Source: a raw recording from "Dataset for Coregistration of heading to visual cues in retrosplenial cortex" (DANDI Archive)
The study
The authors image calcium activity in mouse retrosplenial cortex, in local neurons or in incoming axons, to ask how this region relates the sense of heading to visual landmarks. Awake mice are head-fixed in an air-floated circular chamber with cues on its wall; a motor turns the chamber and the mouse walks along with the floor, so its heading relative to the cues changed while its head stays still.

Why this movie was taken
It is one of many recordings, from a session where the wall cues were swapped between recordings; it was not chosen for what it shows. Female mouse SKKS090 expresses GCaMP6s in excitatory neurons (Slc17a7-Cre; brighter when a neuron fires). One panel, two-photon fluorescence of cell bodies and neuropil, 2.18 µm per pixel (field about 830 µm). 180 frames, 0 to 53.7 s, 0.3 s apart, each averaging 3 raw frames, binned 2x2 and lightly smoothed; fixed contrast, no motion or bleaching correction. Chamber still 0 to 3.8 s, then turning at about 20 degrees/s from 3.9 s to the end; back at the starting heading at 21.5 and 39.2 s. Whether lights were on, and which cue arrangement was used, is not stated. Brief events may be blurred by averaging; orientation may be rotated or mirrored.

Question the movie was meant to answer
How, if at all, does activity of individual cells relate to chamber movement and to the mouse's heading, and is any relation repeated across turns?

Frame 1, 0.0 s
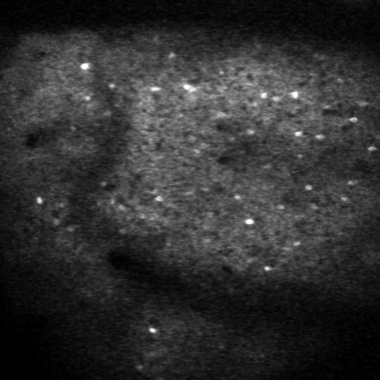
Excitatory neurons of mouse retrosplenial cortex fill this field, their GCaMP6s reporting the calcium that enters when they spike. Retrosplenial cortex receives visual input along with head-direction signals from the anterior thalamus, and in other work some of its cells fire over a limited range of headings. This suits it to anchoring the sense of direction to landmarks. Turning the chamber will change the mouse's heading relative to the cues while its head stays fixed, so visual flow and walking will change too, but the usual vestibular signal of head rotation will be missing.

The chamber is still, and the population looks sparsely active: a couple of dozen cell bodies, roughly 10 to 20 µm across, stand out from a dim, grainy neuropil of dendrites and axons. Small dark spots in that neuropil are probably quiet or unlabelled somata. The broad, curved dark band is probably the shadow of a surface vessel, whose blood absorbs light, so dimness there does not mean silence.

One frame cannot separate firing from high resting GCaMP6s or unhealthy, calcium-loaded cells. Heading tuning would need a cell to brighten at the same heading on successive turns; a response to movement itself should instead begin when turning starts.

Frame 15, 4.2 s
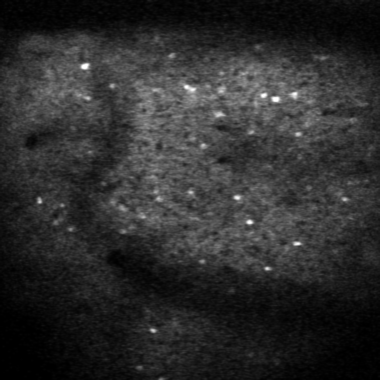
Individual neurons take turns firing while the chamber is still at a fixed heading, so part of this population's activity needs no rotation. The middle cell of the row of three near the upper edge of the bright neuropil goes from dim to bright by 1.5 s and stays bright. A more central cell also lights up by 1.5 s, then is fading by 4.2 s. Another, just above it, brightens at about 3.0 s, and a cell lower in the centre jumps at about the same time, both almost a second before the turn. Meanwhile, a cell left of the bright pair fades by about 2 s, as do several along the right side. Fades over one to a few seconds fit GCaMP6s signal decaying after a burst, so a cell's spikes probably stop earlier than its glow.

These cells change separately, which argues against a shift in focus as the main cause. Internal state, small movements or visual input could drive them. The turn is only about 0.3 s old (roughly 6°), too short to judge a response. The bright pair and a few other cells stay bright throughout, from sustained firing or high resting fluorescence.

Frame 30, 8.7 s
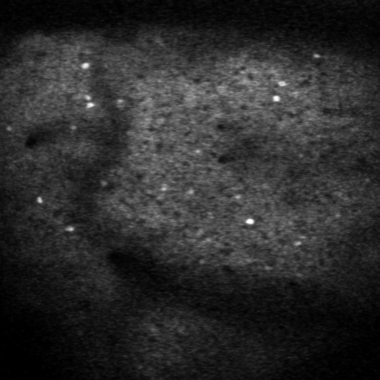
The active set shrinks sharply during the first roughly 95° of rotation, with many cells dropping out and only a few joining. Counting faint cells, the lit population falls by about half within five seconds of turn onset, and the neuropil dims by about 7%. The outer two cells of the row of three fade between about 5 and 7.5 s, as do two touching cells to their left. A cell beyond the lower vessel shadow fades too, though it was already declining before the turn. The middle cell of the row stays bright. The shared decline begins gradually at about 3.3 s, just before motion, and is steepest after it. It fits cells that stopped firing, with GCaMP6s signal lagging behind, but not a response locked tightly to turn onset.

Meanwhile, the lower of a touching pair in the upper left starts to rise at about 5 s and strengthens to 8.7 s, and a cell just above the persistent middle cell is visible from 6 s. With the neuropil falling, a uniform excitatory response to movement is unlikely. Heading, visual flow, walking, reduced arousal or ongoing fluctuation could all contribute; one partial turn cannot separate these.

The pattern of dark somata and vessels changes only slightly, so a focus shift is unlikely to explain the whole loss. The persistently bright lower-central cell shows no obvious heading dependence so far.

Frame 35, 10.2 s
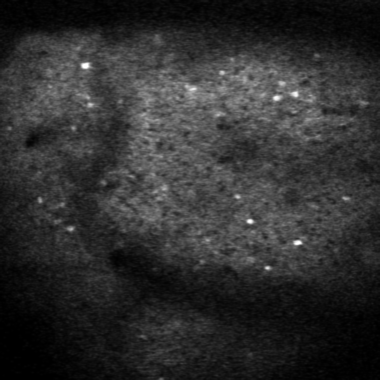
Neurons that had fallen silent during the first seconds of the turn fire again as the heading moves from roughly 95° to 130°. Three of them brighten together at 9.3 s (about 108°): the right member of the row of three, and two cells near the lower edge of the bright neuropil. All three had been lit before the turn and had faded between about 5 and 8.7 s, so this is a re-activation and not a new group. All remain bright at 10.2 s. A small upper-central cluster and a cell at the upper edge of the bright neuropil build more gradually, and a far-right cell recovers near the end.

Meanwhile, the touching pair in the upper left and a cell near the left edge fade, probably after firing stopped. The cell above the row's middle member peaks near 9.6 s and then dims part of the way, staying visible.

Shared onsets suggest common input, perhaps heading or a landmark view, but walking or arousal could also recruit these cells together. Slight tissue displacement may contribute, since a vessel shadow loses definition, though the opposite fades in the upper left argue against it explaining everything. The test is whether this group returns near 27 and 45 s.

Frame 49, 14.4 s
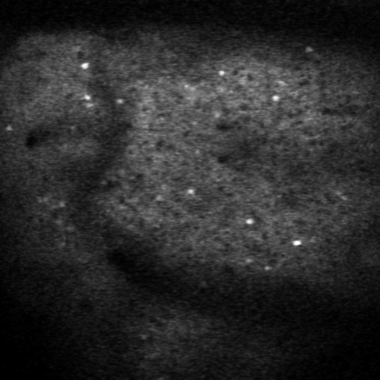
Activity passes to other neurons as the heading goes from about 130° to 215°, so cells are recruited one after another. An upper cell brightens by 11.7 s (about 160°) and dims by 14.4 s. A cell just above the small dark vessel spots peaks near 12.9 s, while a central cell builds from about 12.3 s, is clear by 13.8 s and remains bright. Meanwhile the upper-central cluster fades, one of the adjacent pair in the row goes dim, and of the two lower-edge cells only one stays bright.

Such a sequence could come from heading-tuned input, but spontaneous bursts would look similar within one turn. Repeats near 29 to 32 s would favour heading.

The lower-central cell I had called persistent dims from 11.7 to 13.8 s and recovers by 14.4 s, so its glow is not simply fixed resting fluorescence. One of the upper-left touching cells also returns at 14.4 s, far from its earlier active heading, which weakens a single narrow tuning for it.

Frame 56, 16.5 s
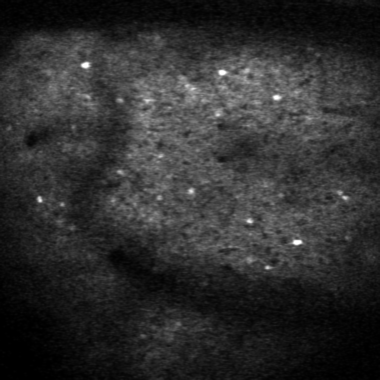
Another group of neurons is recruited as the heading goes from about 215° to 260°. A cell left of the large vessel shadow, lit in the first ten seconds and since nearly dark, builds from about 15 s and is bright by 16.2 s (about 250°). Two neighbours at the far right strengthen over the same period, and a cell at the upper edge of the bright neuropil, already lit, brightens sharply by 15.6 s. Near-simultaneous rises in such distant cells suggest shared input, perhaps heading or visual, but a change in walking or arousal would also fit. Repeats near 33 to 34 s would favour heading.

Other cells argue against one narrow preferred heading: the cell above the small vessel spots brightens again by 15.9 s, only about 60° after its last peak, and the upper-central cluster partly returns after its earlier fade. Meanwhile, the upper of the upper-left touching cells dims, its return brief. Slight focus change may contribute, as some cells dip and recover, but these opposite changes make it an unlikely sole cause.

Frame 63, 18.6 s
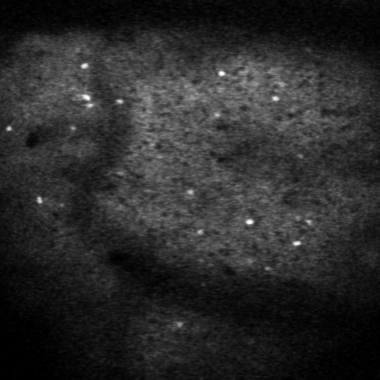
Neurons on both sides of the field become active together as the heading goes from about 260° to 300°. A lower-central cell steps up from background at 17.1 s (about 269°), and a lower-right cell follows from 17.4 s. The upper-left touching pair also starts to rise by 17.4 s (about 275°) and is bright by 18.0 s, when the left-edge cell and a cell within the large vessel shadow have also strengthened. The pair and left-edge cell faded together near 10 s, so their joint return suggests shared input. That return is roughly 160 to 190° from their earlier activity. In rats, some retrosplenial cells fire at two opposite headings in a space with two similar sides (PMC6055052), but walking or arousal could equally recruit this group twice. Returns near 35.5 s and 53 s would favour heading.

Meanwhile the far-right neighbours and upper-central cluster fade, and the cell above the small vessel spots dims after 17.4 s. A slight tissue shift or tilt could exaggerate the fading on the right, but the lower-central and lower-right cells start while others nearby dim, so firing changes probably dominate.

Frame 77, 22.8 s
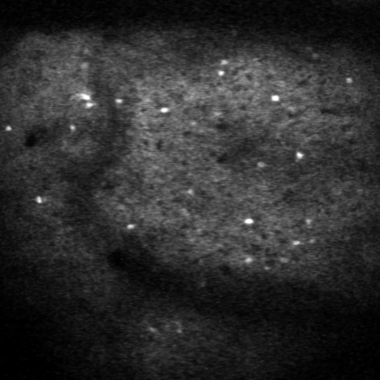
Different neurons are recruited one after another as the mouse passes its starting heading for the first time. A cell just right of the large vessel shadow appears faintly at 20.7 s (about 340°) and is bright from 21.3 s. A right-hand cell and one near the lower bend of that shadow follow at 22.2 s, then a far-right and a lower-edge cell by 22.8 s (about 25°). My notes at the matching first-turn headings, about 4.5 to 5 s, record mostly fading, so a repeat is not evident, although that pass also included the start of motion. Returns near 38 to 40 s would favour heading.

Meanwhile the uppermost left cell fades after 20.7 s. The cell above the small vessel spots peaks again near 20.1 to 20.7 s, its third event at a different heading this turn, which fits recurring bursts better than one narrow heading preference. The touching pair stays lit over about 90°, implying broad tuning or sustained drive. Slight focus drift may contribute, but staggered onsets amid stable cells suggest real firing changes.

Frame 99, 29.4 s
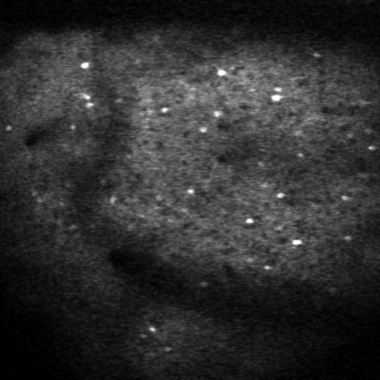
Several scattered neurons start firing together near 24.6 s (about 60°), as the mouse moves from about 25° to 160°. A right-hand cell and a central cell beside the small vessel spots rise from near background, the uppermost left cell rekindles, and the two lower-edge cells that rose together at 9.3 s brighten again, all within a frame or two. Such a step suggests shared input. It is not a heading match, because on the first turn the lower-edge cells were fading at 60° and rose only near 108°. They dip again by about 27 s, and one is bright once more from 28.8 s, which fits recurrent bursts.

A cell just above the persistent middle cell of the row appears by 26.1 s (about 93°) and lasts at least 3 s. It is not the one seen there on the first turn: that cell lies about 15 µm away and is now dark. The uppermost left cell was likewise lit at these headings before, but with no onset there. The touching pair stays lit throughout, while the left-edge cell weakens modestly late in the interval.

No neuron here therefore clearly repeats a first-turn onset. Arousal or walking could recruit the 24.6 s group. The row's middle cell and the lower-central cell stay steadily bright across the step, so a focus change is unlikely to be the main cause.

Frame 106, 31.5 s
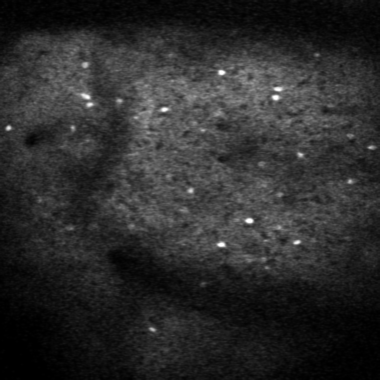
Activity passes to another set of neurons as the heading goes from about 160° to 205°, but the first-turn sequence is only partly repeated. The cell above the small vessel spots is bright until about 30.0 s and has lost about half its signal by 31.5 s, a little earlier in heading than its 12.9 s peak. Because it also fired at other headings, this is weak support for tuning. Against a fixed sequence, the upper of the touching pair stays lit throughout with only a small fluctuation, whereas on the first turn it rose from near background at about 14.1 s. What appears to be the lower-central cell also stays bright through headings where it dimmed before.

A lower-edge cell goes from background to bright between 29.7 and 30.9 s, fast enough for a burst of spikes. The left-edge cell and one in the vessel shadow also rise by about 30.9 s, while the uppermost left cell and several right-hand cells fade. Nearby stable cells make focus change an unlikely sole cause. Heading may bias firing, but walking, arousal or spontaneous bursts remain plausible.

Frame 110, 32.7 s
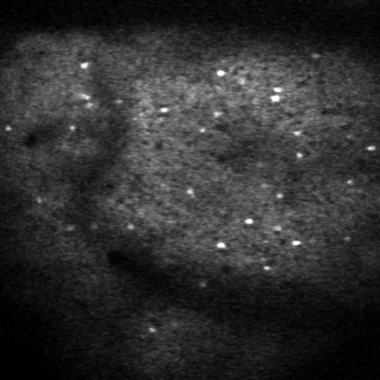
Activity passes to another set of neurons as the heading goes from about 205° to 230°, with little sign of the first-turn order. The cell above the small vessel spots, much dimmed at 31.5 s, returns by 32.4 s (about 220°). It also peaked twice in quick succession last turn, near 12.9 and 17.1 s, but the gap is shorter now and the second peak comes about 40° earlier in heading. The touching pair dims modestly and stays lit, unlike the near-complete fade of its upper member after 14.4 s. Recurrent activity describes these cells better than one narrow preference.

Meanwhile a right-hand cell emerges from background, a lower-edge cell rises sharply and the uppermost left cell rekindles, all by about 32.4 s, suggesting shared input or a change in arousal or walking. Several right-hand cells dip at 31.8 to 32.1 s and recover, probably from slight tissue movement, but the new cells were dim before that dip, so firing probably contributes.

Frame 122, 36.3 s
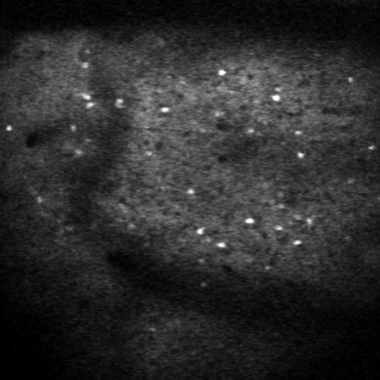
The group first recruited near 18 s becomes active again as the heading goes from about 230° to 300°, the clearest repeat between turns so far. The same lower-central cell jumps from background at 34.2 s (about 260°, against 269° before), and the same lower-right cell rises from 35.4 s (about 283°, against 275 to 280°). The cell within the large vessel shadow brightens again at 35.4 to 35.7 s, within a few degrees of its 18.0 s rise. The left-edge cell and the dimmer, lower touching cell strengthen too, though both were already lit. The cell left of the large vessel shadow, dim since about 28 s, more than doubles within one frame at 33.3 s (about 240°), where it also rose on the first turn.

Not everything repeats: the upper touching cell is bright throughout instead of rising, and the two far-right neighbours that brightened near 16 s stay dim. The cell above the small vessel spots dims around 35.4 s, later in heading than last time.

Shared heading or landmark input is now more plausible, because several cells recover a similar order and position. Walking or arousal could still recur each turn. These onsets outlast any one-frame dip, so a tissue shift does not explain them. Activity near 52 to 53 s is the next test.

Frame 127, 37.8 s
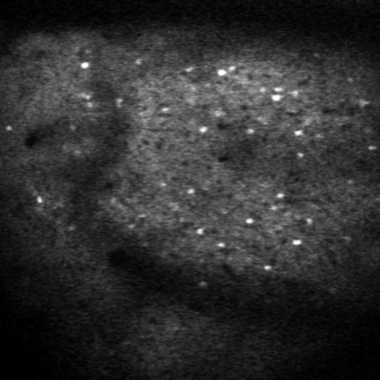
Some neurons drop out while others take over as the heading goes from about 300° to 330°, so the left-sided group's activity was a limited episode. Its touching pair and left-edge cell dim, along with the cell within the large vessel shadow, while the lower-central and lower-right cells stay lit. On the first turn the pair stayed lit through these headings, so its onset repeats better than its duration.

A central cell beside the small vessel spots, dim at 36.3 s, is bright by 37.2 s. The uppermost left cell, a right-hand cell and a lower-edge cell strengthen over the same second. Spike bursts on shared input would explain this, but so would arousal or walking. The uppermost left cell was also lit at these headings last turn, a loose match.

Cells around the persistent middle cell of the row strengthen together by 37.8 s: the one just above it, one on its left that was dark, and the row's right member, which had begun to rise by 37.2 s. A focus shift could contribute, so they need to persist to count as firing.

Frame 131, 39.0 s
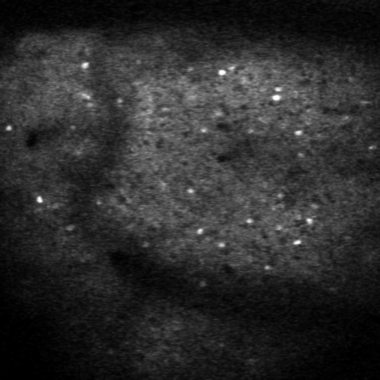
The most persistent neuron in the field begins to fall silent as the heading goes from about 330° to 355°. The lower-central cell, lit almost without a break since the start, loses nearly half its signal by 39.0 s, and several right-hand cells decline with it. This pace fits calcium decay after firing stops. The central cell beside the small vessel spots also dims, by about a third, and the cell right of the large vessel shadow fades after being lit since about 21 s.

The neighbours left and right of the row's middle cell decay to well under half of their 37.8 s level by 39.0 s, a gradual loss more like a brief burst than a focus flicker. The cell just above stays bright, so its rise counts as firing. The cell left of the large vessel shadow brightens strongly by 38.7 s, a lower-right cell strengthens by 38.4 s and stays bright, and the left-edge cell recovers somewhat.

Repeatability is weak here. The uppermost left cell dims modestly, loosely echoing its fade after 20.7 s, but the cell above the vessel spots shows no renewed peak. The vessel spots change shape slightly, so tissue displacement may exaggerate the shared dimming, though the row's middle cell stays bright.

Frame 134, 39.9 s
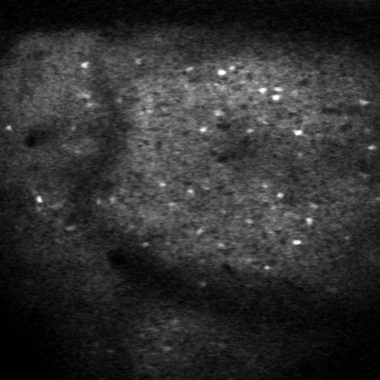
Different neurons are recruited as the mouse completes its second full turn and moves to about 15° past the starting heading. The cell on the left of the row's persistent middle cell rises from 39.3 s to bright at 39.9 s, as expected when calcium builds up over a burst. It lies where one of the flanking cells appeared briefly at 37.8 s, so that was perhaps not only a focus effect. The cell left of the small vessel spots jumps by 39.3 s and stays bright, probably firing again. The once persistent lower-central cell keeps fading, along with two other lower cells.

The recruitment seen at this heading one turn ago does not return. By 39.9 s a right-hand cell and a far-right cell have strengthened, but they are not the ones that fired at 22.2 to 22.8 s: those stay dim, and only the cell near the lower bend of the vessel shadow shows a weak rise. The cell right of that shadow dims instead of returning. This boundary between turns therefore offers no support for heading or landmark input. The vessel spots blur briefly at 39.6 s, so focus may contribute to the weaker changes.

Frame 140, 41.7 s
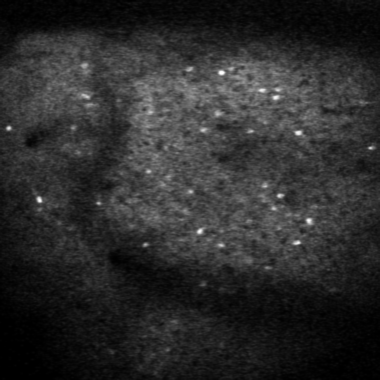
More neurons wind down than start up as the heading goes from about 15° to 50°, with only a few cells joining. The lower-central cell that came on near 17 and 34 s, faint since 39.6 s, is bright again by 41.4 s (about 48°), as expected from a burst of spikes. That is far from the 260 to 270° of its two earlier onsets, so it does not fire at one heading alone. A smaller cell to its upper left emerges from background by 41.1 s and persists, and one near the lower bend of the vessel shadow is also slightly stronger.

Meanwhile the uppermost left cell fades steadily, as do the cell left of the small vessel spots and the upper of the far-right cells, at a pace that fits calcium decay. The other lower-central cell, the one lit for most of the movie, is now almost gone. The cell left of the row's middle member dims but remains lit about two seconds after its rise, which supports firing over a focus flicker.

The uppermost left cell also faded around the end of the first turn, but some 35° earlier in heading, so this is a loose match at best. Slight tissue movement may deepen the shared dimming, though the lower-central rise runs against it. The upper-left cell's return near 42.5 s is the next test.

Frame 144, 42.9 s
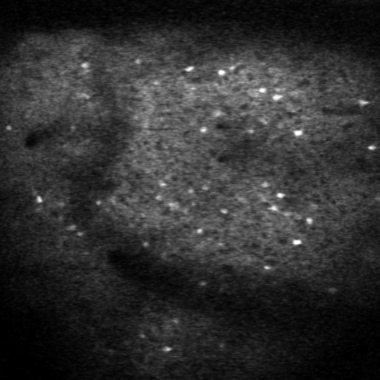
Scattered neurons join the active set as the heading goes from about 50° to 75°. The clearest is a cell beyond the lower vessel shadow, which jumps from near background to bright at 42.0 s and stays lit, as expected from a spike burst. A lower-edge cell rises at the same time, and a far-right cell builds over about a second. Several smaller cells in the lower centre and two left of the vessel shadow emerge by 42.6 s. The left-edge cell, the touching pair and the lower-central cell dim.

Heading repeatability is weak. The uppermost left cell, which rose near 60 to 70° on the second turn, recovers only slightly at 42.9 s, so that test is undecided. The cell left of the row's middle member stays bright here. It sits slightly above the row's original left member, which was fading around 65° on the first turn and is probably a different cell, so the two cannot be compared.

Vessel spots sharpen as the faint cells appear, so a small focus shift may reveal some of them. The abrupt, lasting rise beyond the shadow is more probably firing, on heading, walking or arousal input.

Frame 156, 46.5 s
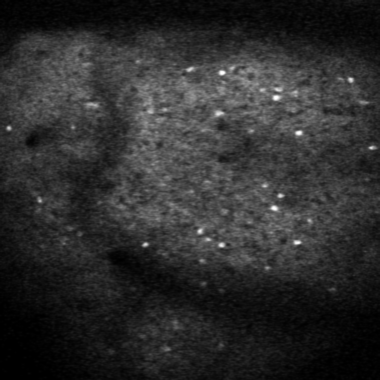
Activity passes to other neurons as the heading goes from about 75° to 150°, with only loose echoes of earlier turns. Two cells near the lower edge of the bright neuropil strengthen together by 43.5 s (about 90°). They are not the pair that rose near 108° on the first turn: one of those stays steadily bright here, and one of the new pair first fired near 30 s. The cell just above the row's middle member brightens at 43.2 s (about 84°), close to its 26.1 s onset at 93°, although it had stayed lit for much of the time between. The row's right member rises from 44.7 s and is bright by 45.6 s (about 130°), somewhat later in heading than its re-activation at 9.3 s, and it missed the second turn altogether.

The cell above the small vessel spots is bright by 45.9 s (about 138°), before its earlier peaks. A cell immediately beside the lower touching cell emerges at 45.0 to 45.3 s, and a far-right cell jumps at 46.2 s. The upper touching cell goes dark and the uppermost left cell fades, so the latter's heading test fails.

Shared dimming at 46.5 s may include slight tissue movement, but these staggered rises probably reflect firing driven by heading, walking or ongoing bursts.

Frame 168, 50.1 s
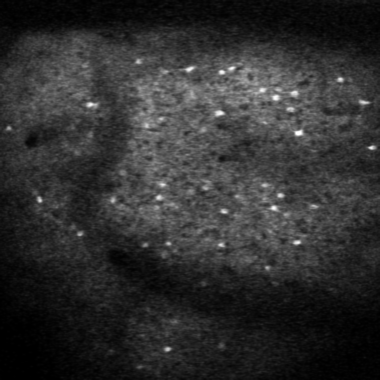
Some neurons drop out and others start up as the heading goes from about 150° to 220°, without a clear repeat of earlier turns. The lower of the upper-left touching cells brightens at 48.6 to 48.9 s (about 195°) and stays bright, next to the cell that came on beside it near 45 s. The rise near this heading on the first turn, at 14.1 s, belonged to the upper cell, which is now dark, and on the second turn both were already lit. Neighbouring cells therefore fired near this heading on different turns, which is not one cell's repeated tuning.

The cell above the small vessel spots dips only slightly near 47.7 s, is brighter again by 48.6 s and then climbs to its highest level so far. This sustained build-up fits neither fixed tuning nor a pair of separate bursts.

Two left-central cells emerge by 47.7 s and persist, probably from firing, while the lower-central cell lit since 41.4 s fades nearly to background. The row's right member and the cell on its left flicker, dimming near 48.9 to 49.5 s, so small focus shifts probably exaggerate their changes.

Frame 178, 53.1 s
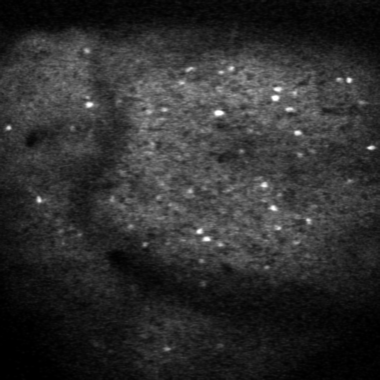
Activity shifts to another group as the heading goes from about 220° to 285°, and much of the awaited group returns. The same lower-central cell that came on at 17.1 and 34.2 s steps up from background at 51.9 to 52.2 s (about 265°), its third onset within about 10° of heading. The same lower-right cell follows at 52.2 to 52.5 s, and the left-edge cell strengthens from 52.2 s. Of the touching pair, one member was already lit and its neighbour is only faint, so that part of the group is incomplete.

A neighbour of the lower-central cell becomes bright by 52.8 s without having taken part near 18 s. A far-right cell jumps at 52.2 to 52.5 s beside one already lit. It also fired at 35.4 s, close in heading, but at 22.5 and 46.2 s as well, so its tuning is not narrow.

Several lower cells fade gradually, as calcium decay predicts. The cell above the small vessel spots stays bright where it dimmed on both earlier turns, further weakening fixed tuning. Three onsets in one cell, with companions, favour heading or landmark input for this small group, but walking could recur at the same headings, and the lower-central cell's extra burst at 41.4 s shows it is not driven by heading alone.

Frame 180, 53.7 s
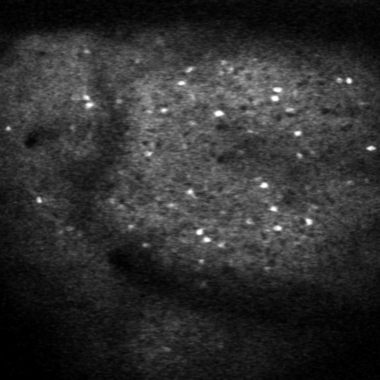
The group that fired near 18 and 36 s gains its remaining members as the heading goes from about 285° to 295°. The upper of the touching cells, still faint at 53.4 s, is bright at 53.7 s and joins its lower partner and the left-edge cell. The cell within the vessel shadow starts to brighten again too. Two lower-right cells and a left-central cell strengthen steadily over 0.6 s, as expected from calcium building up during a burst.

Other changes are less secure. The cell beyond the lower vessel shadow loses much of its signal within 0.3 s, rather fast for GCaMP6s decay, and dark somata sharpen at 53.7 s, so focus may have shifted slightly. That may also exaggerate the touching cell's one-frame jump, which has no later frame to confirm it.

Overall, a few cells, chiefly a lower-central, a lower-right and the left-edge cell, come on at similar headings on all three turns, while most fire irregularly. That suggests heading or landmark input biases some cells, but walking could recur too. No field-wide increase followed chamber movement; lit cells instead dropped by about half around its start.

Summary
Excitatory neurons of mouse retrosplenial cortex are sparsely and changeably active here, with GCaMP6s reporting the calcium that enters as they spike. In other work, this region combines visual and head-direction input to anchor heading to landmarks. While the chamber was still, neurons already switched on and off (by 1.5 s and near 3.0 s). From about 3.3 s, just before turning began at 3.9 s, many cells faded. Lit cells fell by about half by 8.7 s, and the neuropil dimmed about 7%. Activity then passed among scattered neurons: three that had just faded re-lit together at 9.3 s, others came on near 12 to 16 s, and a further set started together at 24.6 s. One group came on near 17 to 18 s, 34 to 36 s and 52 to 53.7 s, about one turn apart. Many other cells fired in irregular bursts, and a few stayed bright for long stretches, including a lower-central cell that fell silent only after about 38 s. Fades over one to several seconds fit calcium decay after firing stopped. Dark somata and vessels changed little, and neighbouring cells changed in opposite directions, so much of the turnover was probably firing.

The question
The movie answers partly. A few cells came on at similar headings on all three turns. A lower-central cell started at 17.1, 34.2 and 52.2 s, within about 10° of heading (259 to 269°). A lower-right cell started at roughly 270 to 285°, and the left-edge cell strengthened at roughly 270 to 300°, though it was already lit on the later turns. A cell within the large vessel shadow and the touching pair joined less completely. More cells switched on near 270° than at the other headings sampled on all three turns. Against this, the lower-central cell also fired near 48°, and other predicted returns failed, including the joint 9.3 s group near 27 s and the cells recruited around 22 s. Across all active cells, similarity between turns was only slightly above chance (11 of 92 cells at a level where about 5 are expected), and aligning the record on a wrong period of 13 s did about as well. Movement evoked no field-wide increase. The fading around its start came once and began slightly early, so it cannot be attributed to motion. Three turns, the last incomplete, cannot separate heading from landmarks, walking or chance.

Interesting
1. The active set drifts slowly. Of about 50 lit cells at 41.7 s, 37 are still lit at 53.1 s although headings differ by about 110°, while the population pattern at the end barely resembles that at 0.0 s. I am fairly sure of the drift, unsure of the cause: sustained firing or changing internal state could produce it, but the background texture also drifts a little, so slow focus change may add to it. Test: add a calcium-independent marker and compare population similarity across time and heading.

2. The loss of activity around turn onset is lopsided: 45 cells dimmed clearly by 7.5 to 10.5 s and 6 brightened. Two other recordings from this mouse and one from each of two other mice, with the same still-then-turn timing, showed no such imbalance (10 to 15 down, 8 to 13 up). It is therefore not a regular response to motion, and a change in arousal may be a better guess. Confidence is low. Test: many turn onsets with pupil and walking tracked.

3. The left-edge cell and touching pair were also active before about 10 s, at nearly opposite headings, possibly reflecting two-peaked tuning or similar views. Confidence is low, because this earlier activity did not clearly repeat. Test: many turns in both directions, with changed cues, darkness, and tracked walking.

